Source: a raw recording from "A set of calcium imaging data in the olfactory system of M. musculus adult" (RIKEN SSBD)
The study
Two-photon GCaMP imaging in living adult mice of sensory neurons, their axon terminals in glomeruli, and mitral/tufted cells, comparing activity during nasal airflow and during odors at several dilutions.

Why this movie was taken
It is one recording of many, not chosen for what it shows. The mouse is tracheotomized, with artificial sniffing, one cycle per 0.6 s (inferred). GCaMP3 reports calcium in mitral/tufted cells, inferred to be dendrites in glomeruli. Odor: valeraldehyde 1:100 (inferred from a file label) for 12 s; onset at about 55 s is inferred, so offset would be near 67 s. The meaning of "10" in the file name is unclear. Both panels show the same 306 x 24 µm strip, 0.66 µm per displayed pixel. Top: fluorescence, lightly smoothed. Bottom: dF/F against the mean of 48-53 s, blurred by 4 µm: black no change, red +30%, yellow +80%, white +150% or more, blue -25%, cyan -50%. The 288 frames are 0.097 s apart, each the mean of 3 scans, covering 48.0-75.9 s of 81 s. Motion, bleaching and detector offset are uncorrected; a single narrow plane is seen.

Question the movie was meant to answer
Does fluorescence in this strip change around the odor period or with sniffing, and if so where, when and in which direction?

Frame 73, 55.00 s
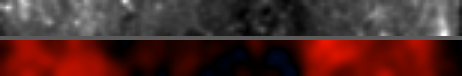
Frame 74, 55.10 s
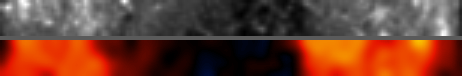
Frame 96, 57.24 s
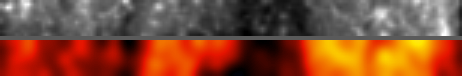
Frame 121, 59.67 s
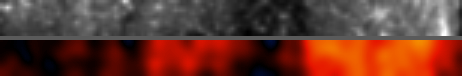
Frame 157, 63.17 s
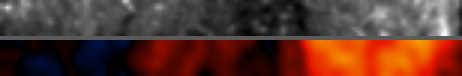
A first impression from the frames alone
The middle tufts start about 0.4 s late and then cycle nearly opposite to both neighbors. Seen: the outer groups rise at 55.0 s, while the middle is still near its mean at 55.10 s. It is strong at 56.75 s, when the outer groups are near lows. At 63.94 s it is high with the outer groups low, and at 64.14 s the reverse. The notes find a faint version of the same opposition before odor. Established in other work cited in the notes: inhalation-linked glutamate release differs in latency between glomeruli (PMC8059884). Inference: a late sensory input or inhibition from neighbors could make neighboring glomeruli take turns within a sniff. Because the onset delay is over half a cycle, the response could also belong to exhalation or to the following inhalation.

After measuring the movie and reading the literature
Neighboring smell-map patches take turns within each sniff
In four recordings of the same patch of mouse brain during one odor, a middle group of olfactory-bulb dendrites brightened about a third of a second after the groups on both sides on 66 of 68 machine-driven sniffs, so it was brightest when they were dim; the cause was not tested.

The cause of this timing could not be tested: there is one field, one odor and one sniff rate, and no sensory-terminal or flow recording. What can be tested holds up.

Mitral and tufted cells send a dendritic tuft into one glomerulus, the bulb's unit for one receptor type. This strip crosses several tuft groups in a mouse whose nose is ventilated once per 0.6 s. At odor onset the left and right groups rise together, while the middle stays near its mean for another 0.2-0.3 s. At half of the first peak the delay is 0.31-0.36 s in 4 of 4 trials, a little under the reader's 0.4 s. The middle then stays within 75 ms of half a cycle behind the right group in 66 of 68 cycles (mean 319, SD 23 ms), while the left group is in step with the right in 68 of 68. In the main movie the middle correlates at -0.81 with the right group, and left with right at +0.97. First and last peaks of the middle follow those of the right group in all four trials, so it lags and does not lead.

Averaging three scans, smoothing and excerpting treat all groups alike and cannot invert one of them. A scan takes about 36 ms; lateral shift is at most 0.11 pixel. Axial focus was not measurable.

Several measurements narrow the account. Before odor the middle's faint rhythm lags the left group by 210-267 ms, less than the 313-326 ms during odor, in all four trials; so the delay is not wholly fixed, and the earlier opposition is incomplete. The dim gap is also late, and the dark profile carries some signal, so the borders of the late group are not exact. In favor of late drive over inhibition, the middle does not dip when the neighbors first rise (+0.001 ± 0.018), and its cycle amplitudes do not vary against theirs. Neither result excludes inhibition, which is published for late glomeruli (PMC12236928). A response to the following inhalation is unlikely, since the middle rises before the neighbors' second rise. Late inhalation and outward flow cannot be separated.

The nearest opened paper, PMC8059884, shows that glomeruli driven by one odor differ in latency; PMC6397951 and PMC6597857 agree. What is added is one sustained, near-opposed trio in one field. The probable source, Iwata et al. 2017, could not be opened; the label 'Fig5-S5' suggests these trials are plotted there (inference). A change of sniff rate would show whether the lag or the opposition is kept.

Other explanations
1. Inhibition from early neighbors, or within the glomerulus, delays M. For: the opposition; the lag lengthens once the neighbors are strongly active; PMC12236928 reports early glomeruli suppressing mitral/tufted cells of later ones. Against: no dip before the first rise in the mean of 4 trials; detrended cycle amplitudes of M do not vary against the neighbors' (M-R1 r = 0.28, 0.09, -0.35, 0.08; M-L r = 0.09, 0.21, -0.20, -0.15). Neither excludes it. 0.35.

2. Outward flow (exhalation phase) drives M. For: half-cycle delay. No flow trace, so it cannot be told from late inhalation; a form of late drive, about 0.2 of the 0.5.

3. M answers the following inhalation. Against: M begins to rise before the neighbors' second rise and peaks between their first and second peaks. 0.03.

4. M leads by 0.28 s. Against: first and last peaks follow R1's in 4 of 4 trials. 0.02.

5. Scan timing, motion, focus, detector droop, averaging or display. Three-scan averaging (0.097 s) and light smoothing blur time and space equally for all groups and cannot invert one of them; the excerpt is continuous. Lateral shift is small. Axial focus cannot be measured; it would not give a delayed odor onset of the same size. 0.03.

6. Indicator or cell-type speed. Opposition survives a leaky-integration correction with an assumed 0.4 s. Mitral cells lock later than tufted cells (PMC7378796), so a difference in cell mix could contribute. Counted in 'other'.

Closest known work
Nearest opened: PMC8059884 (passages read). Same: glomeruli responding to one odor differ in onset latency and time course of glutamate input to mitral/tufted tufts; 10th-90th percentile onset about 192-451 ms with slow artificial inhalation. Differs: glutamate, 0.25 Hz, no opposed cycling; in awake mice the same-field spread was only about 27 ms. What is left as new: one trio of adjacent tuft groups with a lag near half a cycle, sustained for 12 s, in one field.

PMC6597857 (passages): artificial inhalation, calcium in several cell types, wide latencies; single slow inhalations.

PMC6397951 (passages): aldehydes; onset set by glomerulus over about 150 ms; juxtaglomerular cells.

PMC7378796 (passages): preferred sniff phases of sensory terminals, tufted and mitral cells; not neighboring glomeruli under odor.

PMC12236928 (passages): early glomeruli suppress mitral/tufted cells of later ones; supports rival 1.

PMC5179112 (passages): respiration phase shapes mitral/tufted responses; background.

Iwata et al. 2017: not opened; probably the same data.

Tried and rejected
Repeated frames and saturation; lateral motion; scan timing; phase lead; following inhalation; indicator decay alone. Looked for and not found: a dip in M before its first rise, push-pull of cycle amplitudes, full opposition before odor. Not wholly fixed lag: pre-odor lag is shorter. Withdrawn from the first draft: that the dark profile does not respond, and that the late phase before odor simply supports a fixed delay.

